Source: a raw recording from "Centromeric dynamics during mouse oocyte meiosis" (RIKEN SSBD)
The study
Confocal time-lapses of mouse oocytes in meiosis, concerning SUMO, PIAS ligases, Sgo2 and PP2A at centromeres, and centromeric cohesion.

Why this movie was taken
It is one of several recordings of oocytes expressing dominant-negative PIAS tethered to kinetochores through CENP-C. In this one the linker is, by its name, a cleavable Rec8 fragment (mNeonGreen-PIAS(dn)-Rec8f-CENP-C); companion movies use a version named as non-cleavable (nc). The set was presumably made to compare the two. Left panel: fluorescence, maximum projection of 10 planes 2.6 µm apart; green is mNeonGreen on the fusion, magenta is H2B-mCherry (chromosomes). Right panel: transmitted light, middle plane only. 145 frames, about 5.58 min apart, 0 to 803.1 min; 0.119 µm per pixel, 30 µm field. The stage at the first frame is not recorded. Seven frames are missing and black. Whole-field jumps are probably the microscope re-centring. Images are smoothed, gamma 0.8, with one fixed contrast per channel, so a weak channel may show mostly background; bleaching is uncorrected. The projection hides depth, and the small field omits much of the cell.

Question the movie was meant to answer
Where is the tethered fusion over time, and how do the chromosomes behave during meiosis in an oocyte expressing it?

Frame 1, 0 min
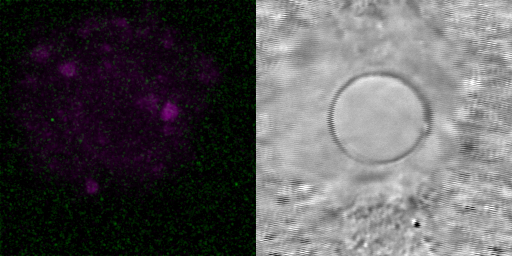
This is a mouse oocyte still arrested in prophase I, with its nucleus, the germinal vesicle (GV), intact. Transmitted light shows a smooth, round nucleolus about 12 µm wide inside a clearer nucleoplasm with granular cytoplasm beyond. Faint H2B-mCherry fills an area about 24 µm across, a fitting size for the GV. Its brighter clumps are probably chromocentres, where pericentromeric heterochromatin from several chromosomes gathers; the brightest lies at the nucleolar edge in projection. Chromosomes are not yet individually condensed, and no complete chromatin ring around the nucleolus is evident, though the reporter is too weak to classify chromatin state.

When meiosis resumes, the GV normally breaks down, bivalents condense and a spindle aligns them. Separase then cleaves Rec8 cohesin on chromosome arms, separating homologues, while Sgo2-PP2A keeps centromeric Rec8 dephosphorylated and uncut, holding sister chromatids together until meiosis II.

The fusion should use CENP-C to bring dominant-negative PIAS to kinetochores, interfering with local SUMO ligation; if separase cuts the Rec8 linker, the mNeonGreen-PIAS part should be released. For now, the mNeonGreen channel is dim and grainy, with no centromere foci, and is weaker over the GV than over the cytoplasm, at about 0.6 of its level. The little fusion present is probably kept outside the nucleus, although cytoplasmic autofluorescence could give the same contrast.

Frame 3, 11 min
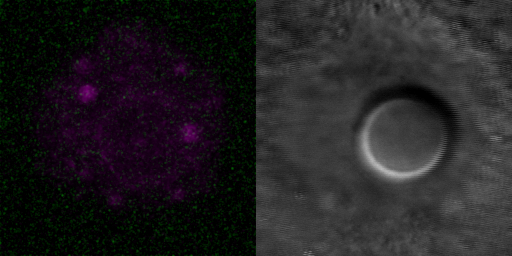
The oocyte remains in prophase arrest: its nucleolus is still a single smooth sphere and dim H2B-mCherry still fills a GV-sized area, so GV breakdown has not begun.

Within the GV, the chromatin is mobile. The two brightest clumps, probably chromocentres, keep nearly the same spacing, but fainter clumps change position relative to them, and the one beside the nucleolar-side clump is no longer distinct by 11 min. A uniform shift of the field cannot explain that; the nucleus may be rotating or tilting, or chromocentres may be moving within it. In other mouse oocytes, actin- and microtubule-driven cytoplasmic forces agitate the GV and its chromatin, and could do so here.

The nucleolus looks narrower, about 10 µm, but its edge is shadowed and the transmitted light has fallen to about a third, so an optical disturbance is likelier than disassembly. mNeonGreen stays weaker over the GV than over the cytoplasm and forms no centromere foci, giving no evidence yet of kinetochore loading.

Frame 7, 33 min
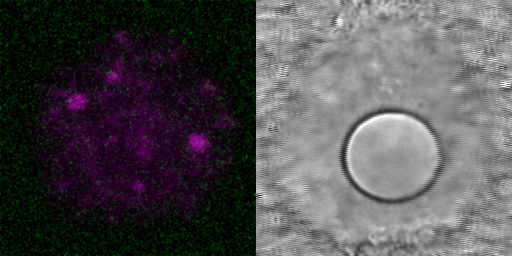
The oocyte is still in prophase arrest. The GV keeps its clear nucleoplasm, and the nucleolus is again sharp-edged at about 11 µm, so it did not shrink.

Inside the GV, chromatin continues to rearrange. The two brightest clumps, whose spacing had been steady, moved from about 13 to 16 µm apart in projection, mostly within one 6 min step, and are now about 15 µm apart. The one previously at the nucleolar edge now lies clear of it, so that apparent contact was not a stable attachment. A fainter clump beside the other bright one seems to swing around and away from it, though its identity is uncertain between frames. Rotation or tilting of the nucleus could explain much of this, with some independent chromocentre movement.

H2B-mCherry clumps are modestly brighter, probably because the reporter is accumulating, and no individual condensed bivalents have appeared. mNeonGreen has also brightened in the cytoplasm, by roughly half since 0 min, but remains at about two thirds of that level over the GV, with no centromere foci. The fusion is therefore probably being made in the cytoplasm while an intact nuclear envelope keeps most of it from the centromeres.

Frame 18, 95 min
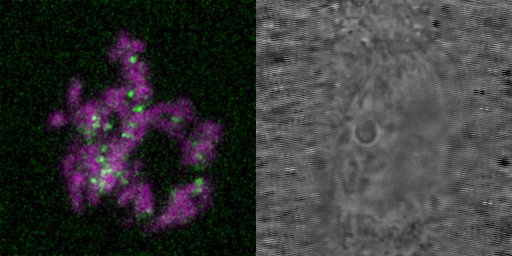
The oocyte has left prophase arrest. Between 73 and 84 min its GV breaks down: the GV outline, still traceable at 73 min but apparently indented on one side, loses its crisp edge by 84 min. The nucleolus, about 11 µm wide at 73 min, is an irregular 6-8 µm body at 78 min and a roughly 3 µm sphere by 84 min, probably a remnant left as CDK1 activity halts nucleolar transcription and disperses its components.

Chromatin condenses before the envelope goes. By 67 min it has withdrawn from much of the nucleoplasm, largely around the nucleolus, and by 95 min it forms thick, elongated bodies, probably bivalents, still clustered and unaligned. H2B-mCherry brightens through this compaction and probably continued reporter accumulation.

mNeonGreen stays lower over the GV than in the cytoplasm until about 73 min, and that difference has faded by 84 min. Foci first show on the chromosomes at 84 min, are distinct at 89 min and brighten further by 95 min, as expected for CENP-C-directed kinetochore loading. Such prompt loading suggests that nuclear breakdown admits fusion already waiting in the cytoplasm, with continuing synthesis perhaps adding to it. Foci this early say nothing yet about linker cleavage, which would await separase activation.

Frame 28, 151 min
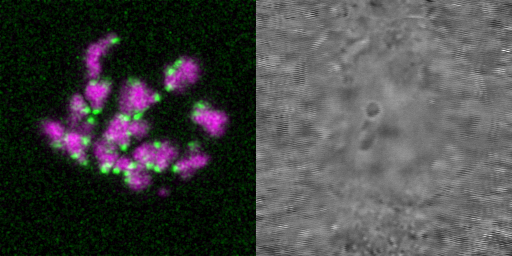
The oocyte is in early prometaphase I, and its chromosomes resolve from a tangled cluster into short, compact bodies, mostly distinct by 134-139 min and probably bivalents, with some overlapping in projection. H2B-mCherry brightens, consistent with further condensation. By 151 min the bodies lie in a loose arc with no metaphase plate; microtubules, unseen here, are probably beginning to move them. An outlying body looks stretched with a focus at its tip, possibly under tension, although tilt could also lengthen it.

mNeonGreen foci brighten to a plateau by 106-117 min and increasingly sit at the ends of these bodies, where centromeres of mouse telocentric chromosomes belong. The fusion is thus well loaded, with no sign of release, as expected while separase is inactive.

The nucleolar remnant shrinks to below 2 µm. A smooth zone bounded by a partly folded edge surrounds the chromosomes at 106-139 min, then fades. It is probably the former nuclear territory, edged by collapsed envelope remnants or by organelles that have not yet moved in.

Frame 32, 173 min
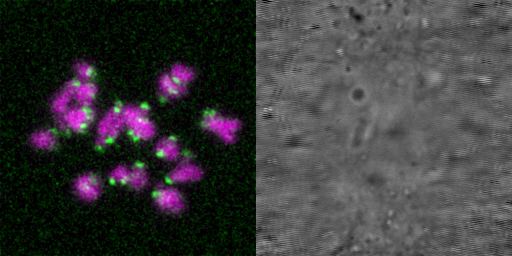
The oocyte is in prometaphase I, and its bivalents are spreading apart. Most of the separation comes between 156 and 162 min, when the crowded lower part of the cluster breaks into separate bodies with clear gaps. By 173 min the bodies span about 25 µm, against 22 µm at 151 min, still without a metaphase plate. In other mouse oocytes, microtubules first form an apolar spherical spindle, and chromosomes then move over its surface toward a belt at the future equator (PMC12457643). A growing ball of that kind probably drives this dispersal, but microtubules are unlabelled and no belt is clear.

The stretched outlying body shortens by 156 min and lies closer to its neighbours by 162 min, so it either relaxed or tilted; sustained tension is not supported. At 173 min a central body carries mNeonGreen foci at both ends. It could be one bivalent with homologous centromeres facing apart, or two bivalents overlapping side by side, so it is not evidence of biorientation.

The fusion stays at kinetochores with no sign of release, and a nucleolar remnant under 2 µm persists.

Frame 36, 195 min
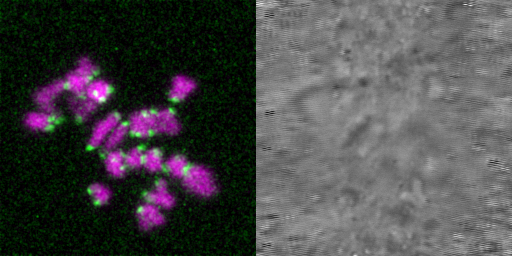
The oocyte remains in prometaphase I, but some bivalents have started to share an orientation, while the dispersal seen earlier has stopped and slightly reversed. By 178 min the central body resolves into two thin parallel rods.

Both rods persist through 195 min, the longer about 5 µm, with foci toward opposite ends. Homologous kinetochores are probably being drawn apart along a common axis while intact arm cohesion resists. This suggests emerging spindle bipolarity, though microtubules are unseen and stable attachment is unproven.

An outlying bivalent apparently moves about 3 µm inward relative to the others between 178 and 184 min, and by 195 min several lower bodies form a loose row. Congression may be beginning, but other bivalents remain scattered and differently oriented, without a metaphase plate. The fusion remains at kinetochores, with no sign of linker cleavage.

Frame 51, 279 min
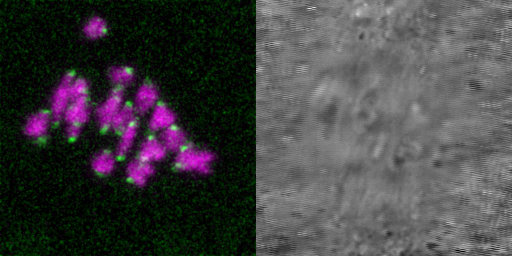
The oocyte's bivalents are becoming organised along one shared axis in prometaphase I, as expected if the spindle is becoming bipolar. This progress is not steady: through 212-234 min the chromosomes remain in loose groups. By 251 min a neighbouring pair of bivalents lies parallel, and by 268-279 min several elongated bivalents share a nearly common direction, many with mNeonGreen foci toward opposite ends. A clear central one is about 4.5 µm long, consistent with homologous kinetochores pulled toward opposite poles while arm cohesion resists. The timing, just over 3 h after GV breakdown, fits control oocytes, whose microtubules make several attempts before a stable bipolar spindle forms at about 3.4 h (PMC7253481).

Apart from one bivalent, the chromosomes now span about 14 µm along that axis, against roughly 20 µm at 195 min, forming a broad, uneven belt rather than a metaphase plate. The exception lies about 6 µm from its nearest neighbour on the poleward side, and probably lacks stable biorientation; it was close to the group at 262-268 min and has moved out again. Another outlier strays from about 240 min and has probably rejoined by 268 min.

Fusion foci persist at kinetochores, with no evidence of linker cleavage.

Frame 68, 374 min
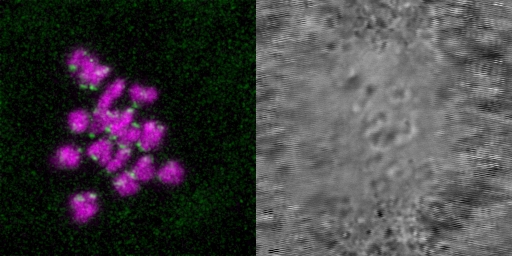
The oocyte remains in prometaphase I, and its bivalents have gained and then lost much of their ordered arrangement. At 296 min several long bivalents lie parallel in an uneven belt, many with mNeonGreen foci at opposite ends, probably biorientated. From 323 min they look shorter and crowd together, and no metaphase plate has formed by 374 min.

The chromosome assembly also seems to turn. Its long axis swings by roughly 40°, mostly after 340 min, and the few elongated bivalents tilt the same way, suggesting that the spindle is rotating. Tilt in depth could account for some apparent rounding, but attachments may also be unstable.

The 279 min outlier probably rejoins the group by 323 min. Another, probably one chromosome throughout, stays about 5-6 µm away from 323 min; at 374 min its foci face the group rather than opposite poles.

mNeonGreen foci are dimmer but still on chromosomes. Bleaching or depth could explain this, and without homologue separation it is not evidence of linker cleavage.

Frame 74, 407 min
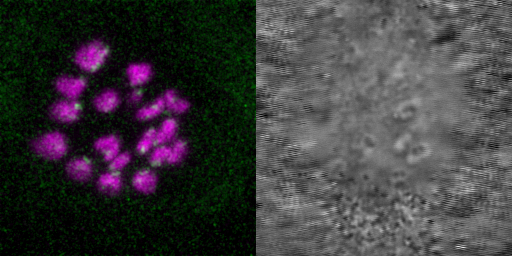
The oocyte remains in prometaphase I, and its crowded bivalents open into a loose ring. At 379-385 min several central bivalents lengthen again and lie roughly parallel, so the ordered arrangement that seemed lost by 374 min partly returned. They then spread apart, mostly from 396 to 407 min, changing the assembly from about 20 × 15 µm to nearly 19 × 19 µm around an open centre.

Many bivalents now look round. The spindle has probably tilted toward the viewer, showing a chromosome belt nearly end-on, although elongated bivalents on one side still lie obliquely. Unstable attachments scattering chromosomes remain possible. The former outlier now sits on the ring's edge, largely because others spread around it.

Roughly 17-18 bodies are countable, fitting intact, partly overlapping bivalents rather than separated homologues. mNeonGreen foci are bright at 390 min and faint at 407 min; this fluctuation suggests depth or orientation, not linker cleavage.

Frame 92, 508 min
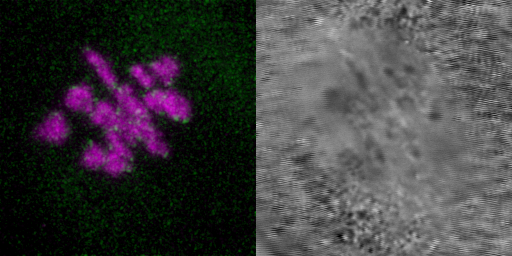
The oocyte is still in prometaphase I, about seven hours after GV breakdown. Its bivalents draw together again without forming a metaphase plate. The ring persists at 424 min, then breaks unevenly into rows with a gap between them at 441-457 min, and by 474 min many bivalents crowd into a central mass. Because neighbours regroup rather than turning as one belt, spindle tilt alone, my preferred reading at 407 min, no longer suffices; chromosomes are probably also changing position on the spindle.

By 508 min several bivalents lie parallel again. One on the edge is about 5.5 µm long and narrower than at 474 min, suggesting strong pulling on homologues still joined by arm cohesion. Rounder bodies to one side remain outside the group, either seen end-on or not biorientated. Repeated ordering and loosening suggests unstable attachments, but without a control it cannot be attributed to PIAS inhibition.

Weak mNeonGreen foci remain on chromosomes, and homologues have not segregated, so linker cleavage is not indicated.

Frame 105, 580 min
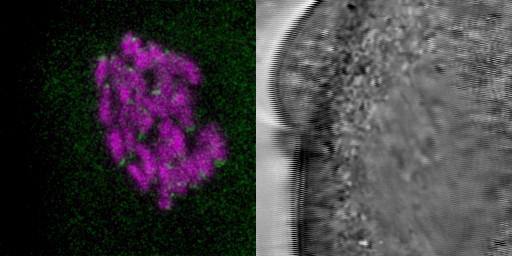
The oocyte first gathers its bivalents into a compact belt on a visible spindle, then probably enters anaphase I. The outlying bivalent approaches the group through 547 min and joins it by 558 min, so late congression succeeds despite the earlier instability. Fine fibres in an organelle-poor zone, visible from about 524 min and clearest at 547-574 min, run roughly across the belt, giving the first direct support for a spindle. The cell edge, outside the field through most of prometaphase, comes within about 15 µm of the chromosomes by 547 min, so the spindle has probably moved toward the cortex, as it normally does 4-7 h after GV breakdown (PMC6168559).

The belt is intact at 574 min. By 580 min the chromosomes have abruptly spread from about 12 to 21 µm along approximately the fibre axis, and many thinner, more numerous bodies appear. Separase has probably cut arm Rec8, letting homologues part. Two clean sets are not yet resolved, so spindle tilt or renewed scattering remains possible. This comes about 8.3 h after GV breakdown, within the usual 7-9 h (PMC6168559). The cortex now bulges beside a notch, perhaps beginning polar body extrusion, but no chromosomes lie inside the bulge.

Sparse mNeonGreen foci persist among the separating bodies. If this is anaphase, the linker is not fully cleaved or released yet; centromeric Sgo2-PP2A could be protecting it.

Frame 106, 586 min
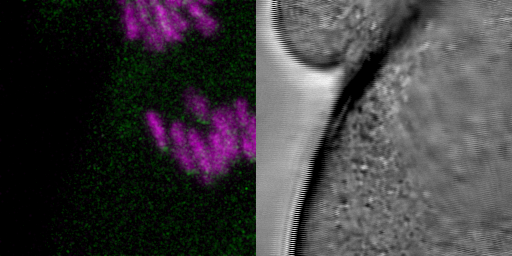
The oocyte is in anaphase I. Its homologues have parted into two sets of parallel, rod-like chromosomes with a gap of about 5 µm between them, which settles the doubt left at 580 min and makes spindle tilt or scattering unlikely. Separase has therefore probably cut Rec8 on the arms, while centromeric Rec8 should still join sister chromatids, though the sisters are not resolved here. In the set better in view, several rods carry an mNeonGreen focus at the poleward end, with arms trailing, as expected when microtubules pull telocentric chromosomes by their kinetochores. One fainter chromosome trails toward the midzone, its focus also facing poleward.

The cortical notch has become a deeper cleft, consistent with polar body furrowing. The second set lies near it, but projection and cropping prevent assigning it to the bulge.

A few fusion foci survive homologue separation, so linker cleavage is not complete at kinetochores. The brightest are about a third dimmer than at 580 min, but part of the chromosomes is cropped, and foci dim by a similar fraction at this stage in companion oocytes carrying the non-cleavable linker. The dimming is therefore no evidence of release.

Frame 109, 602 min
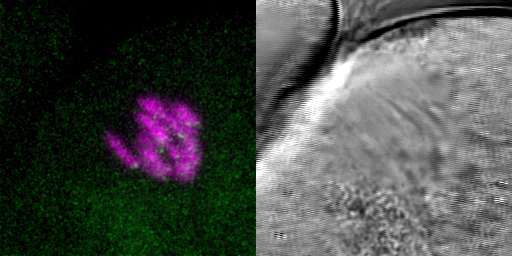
The oocyte completes most of homologue segregation and is extruding its first polar body. The gap between the two chromosome sets widens from about 5 to 8-9 µm by 591 min and about 15 µm by 597 min, after which the outer set leaves the field. At 597 min that set lies in projection on the bulge side of a continuous boundary, so the bulge can now be read as the polar body. Furrow closure looks nearly complete in this plane, though a narrow bridge could persist.

The retained chromosomes compact into one mass, and the fainter laggard is no longer distinct by 597 min, probably having joined them. One rod splays off the edge, with an mNeonGreen focus at its inner end. Dark curved lines in the organelle-poor zone coincide with the chromosome mass, so they are probably chromosome arms; fainter striations on the polar body side may be spindle fibres.

Several fusion foci remain on this set, so the linker is not fully cleaved. Diffuse cytoplasmic mNeonGreen looks stronger, but the re-centred field shows more of the oocyte interior, and similar brightening occurs in companion oocytes with a non-cleavable linker and in one that never enters anaphase, so this need not mean release.

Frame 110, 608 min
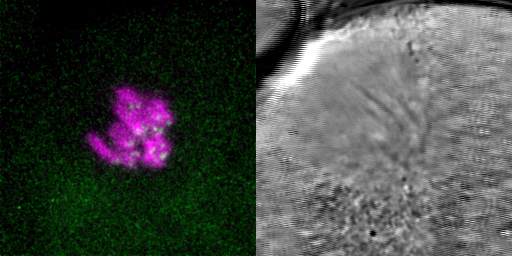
The oocyte seems to have finished the fast part of anaphase I and settles into late anaphase or telophase. Its retained chromosomes stay about 14 µm from the boundary with the polar body, so the rapid poleward movement seen through 597 min has largely stopped. The main mass remains about 8 µm wide, while the splayed rod draws in slightly, its free end now about 3 µm from its neighbours. Dragging by its kinetochore could do this, as could a small tilt.

mNeonGreen foci are clearer and more numerous than at 602 min, many on the inward side of the mass, where centromeres should lead. Depth or orientation may have improved their visibility; either way, extensive release at anaphase onset is less likely, and much fusion probably remains attached. The boundary with the polar body remains continuous in this plane.

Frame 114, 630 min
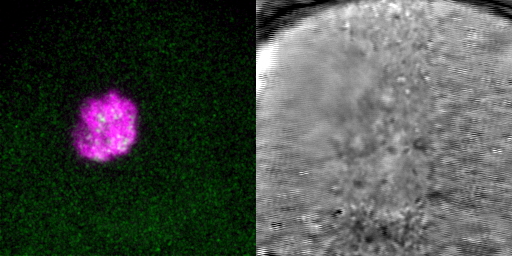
The oocyte is in telophase I, and its retained chromosomes gather into a single tight mass. The assembly shrinks from about 10 × 10 µm at 608 min to about 8 × 9 µm, mostly by 625 min. The splayed rod folds in with it and is no longer distinct, so that earlier inward drift was probably real retraction. In mitotic cells, changes at chromosome surfaces cluster chromosomes at exit, and something similar may act here. Mouse oocytes normally enter meiosis II without rebuilding a nucleus, and the mass shows no expansion suggesting decondensation.

Fine lines running from the polar body side toward the chromosomes weaken and are indistinct by 625-630 min. Spindle fibres may be disassembling or reorganising, but a focal shift could also hide them.

Several mNeonGreen foci persist on the mass, many along its inward side, about 50 min after homologues began to part. Their brightness recovers as the chromosomes compact, but crowded kinetochores overlap in projection, and the same recovery occurs in companion oocytes with the non-cleavable linker. Some fusion therefore remains uncleaved at kinetochores, perhaps shielded by Sgo2-PP2A or cut inefficiently; how much cannot be told from this rise.

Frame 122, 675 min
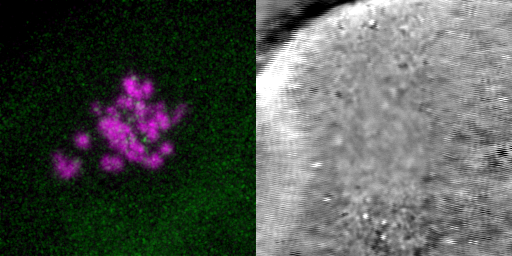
The oocyte goes straight from telophase I into meiosis II, with no sign of rebuilding a nucleus, and is now probably in prometaphase II. Its compact chromosome mass stretches from about 9 µm at 636 min to 13 µm at 658 min while staying coherent, then breaks up quickly. At 664 min bodies trail from one end, by 669 min separate bodies appear, and by 675 min they span about 17 µm, with several outliers and no plate. Individualisation thus comes about 90 min after anaphase began, close to the roughly 80 min of segregation and interkinesis in untreated oocytes (PMC6680117). CDK1 activity is probably rising again, with a new spindle pulling or pushing the clustered chromosomes apart, although no fibres are clear around them.

These bodies should be dyads, sister chromatids joined by centromeric Rec8. One outlier is rod-like at 669 min and roughly V-shaped at 675 min, perhaps showing splayed arms, but single chromatids and dyads cannot be told apart. Scattering alone is therefore no evidence of lost cohesion, and companion oocytes of both versions scatter in the same way.

A few weak mNeonGreen foci remain among the chromosomes about 95 min after anaphase began. Incomplete cleavage could explain them, as could fresh fusion loading once separase is inhibited again.

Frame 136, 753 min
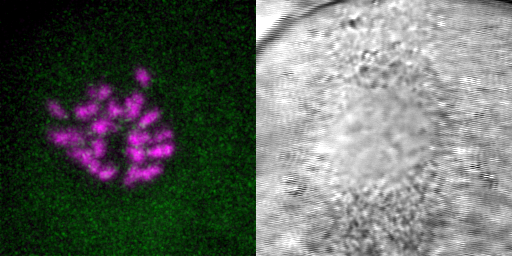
The oocyte is in meiosis II, in prometaphase or possibly already with a plate seen end-on, and its chromosomes spread through a rounded domain over the forming spindle. The tangle opens mainly between 675 and 703 min: outliers rejoin, and separate bodies become fairly evenly spaced across about 15 × 13 µm. That arrangement largely holds until 742 min. Chromosomes lie over an organelle-poor zone whose edge sharpens to about 12 µm across by 753 min. Its round outline, without the fibres seen across the meiosis I belt, suggests that the spindle points toward the viewer. In a companion oocyte with the non-cleavable linker, an equally spread rosette over a round zone later turned side-on as a plate about 13-14 µm long on an elongated spindle. Spread chromosomes here therefore do not show failed alignment.

By 753 min a gap opens centrally, several rods on one side lie parallel, and two bodies sit at the margin. With no two sets moving apart, this suggests rearrangement or a tilted ring rather than anaphase II.

Roughly 20-25 bodies are countable at 703 min, compatible with mostly intact dyads (20 expected), but overlap and unresolved arms prevent excluding some single chromatids. mNeonGreen foci are faint, partly because diffuse cytoplasmic signal has nearly doubled since telophase. That rise also occurs without a cleavable linker or without anaphase, so it points to continued synthesis or background rather than release.

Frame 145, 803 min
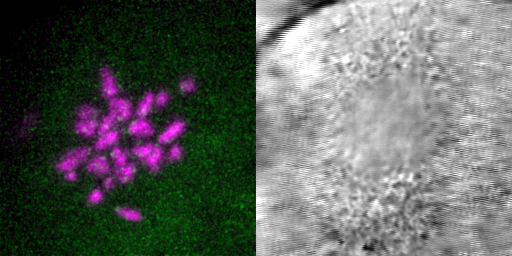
The oocyte ends the recording in meiosis II, about 200 min after polar body extrusion, with no plate recognisable in this view. The central gap seen at 753 min closes by 770 min without two sets moving apart, which argues against anaphase II. Several rods lie parallel at 786-792 min, but by 803 min this order loosens and the assembly grows from about 15 × 14 to 17 × 18 µm.

Individual chromosomes make excursions: one probably drifts outward and returns between 753 and 770 min, whereas by 803 min a rod lies about 4 µm beyond its neighbours, outside the 12 µm organelle-poor zone in projection. Those chromosomes are probably not stably attached. For the rest, two readings remain. The round clear zone suggests a spindle pointing toward the viewer, which would spread even an aligned plate into a disc. Alternatively, prometaphase II is prolonged, since untreated oocytes congress within about 70 min of individualisation (PMC6680117) and more than 130 min have passed. Weakened centromeric cohesion could prevent alignment, but the roughly 20-25 countable bodies do not reveal it, and dyads seen end-on look small and round too.

Sparse mNeonGreen foci at 770-792 min suggest that some fusion remains, so complete linker cleavage is unsupported; partial release remains possible. One companion of each linker type forms a side-on plate within about 3 h of anaphase, while another non-cleavable one shows its plate only after about 6 h, so this late spread cannot be assigned to the linker or to PIAS inhibition.

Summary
Meiosis I separates homologues when separase cuts Rec8 on chromosome arms; protected centromeric Rec8 should hold sisters together until meiosis II. This oocyte starts in prophase arrest with an intact GV that largely excludes the fusion. Chromatin condenses by 67 min and the GV breaks down around 73-84 min, when the nucleolus collapses and the fusion quickly loads onto chromosomes (84-95 min). Bivalents disperse by 173 min, then repeatedly align and loosen (279-508 min), including a ring at 407 min, probably a belt seen end-on. They form a compact belt by 558 min on a spindle now near the cortex. Anaphase I begins between 574 and 580 min, about 8.3 h after GV breakdown and within the usual 7-9 h (PMC6168559), with two sets clear at 586 min and a polar body essentially formed by about 602 min. The retained chromosomes compact by 630 min without visible nuclear rebuilding, stretch, and scatter by 669-675 min, probably as dyads in prometaphase II. They then spread over a round organelle-poor zone to 803 min, either still unaligned or as a plate on a spindle pointing toward the viewer.

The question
Partly answered. The fusion is mostly cytoplasmic before GV breakdown, then forms kinetochore foci, often at bivalent ends (89-173 min). Foci weaken over meiosis I, dim further at anaphase, and recover on the compacted retained chromosomes (608-630 min), so complete release at anaphase I is unsupported. The comparison does not reveal a cleavage signature: foci dim and recover in the same way in three non-cleavable oocytes, and in early meiosis II they keep about 45-65% of their late meiosis I contrast in both groups (this oocyte and one other cleavable, three non-cleavable). With so few oocytes, overlapping foci and per-movie contrast, partial cleavage is not excluded. Diffuse cytoplasmic signal rises late in both groups, and in a cleavable oocyte that never enters anaphase, so it does not report release. Homologues segregate on time (586-597 min). Whether sisters remain paired is unresolved, and every companion carries dominant-negative PIAS, so no defect can be attributed to PIAS inhibition without an untethered or wild-type control.

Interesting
1. Bivalents repeatedly order and scatter, yet anaphase starts within about half an hour of the last outlier joining (547-580 min), at a normal time. Similar rings and strays occur in companions of both versions. Error correction with the spindle checkpoint active until then could explain it. The sequence is fairly certain, the cause is not. Track kinetochores in 3D with labelled microtubules and Mad2, and test checkpoint inhibition.

2. The compact post-anaphase mass disperses within about 10 min (658-669 min) and no side-on meiosis II plate is seen. Dispersal is certain and shared by companions. The later spread may simply be an end-on view: a non-cleavable companion shows the same rosette before its plate turns side-on. Poor congression or weakened centromeric cohesion remain guesses. Image the spindle in 3D, and count centromeres on spreads against controls.

3. A small sphere, probably a nucleolar remnant, outlasts GV breakdown by over 90 min (173 min). It could store nucleolar proteins or be inert. Its identity is moderately likely; label nucleophosmin or fibrillarin and follow its fate.

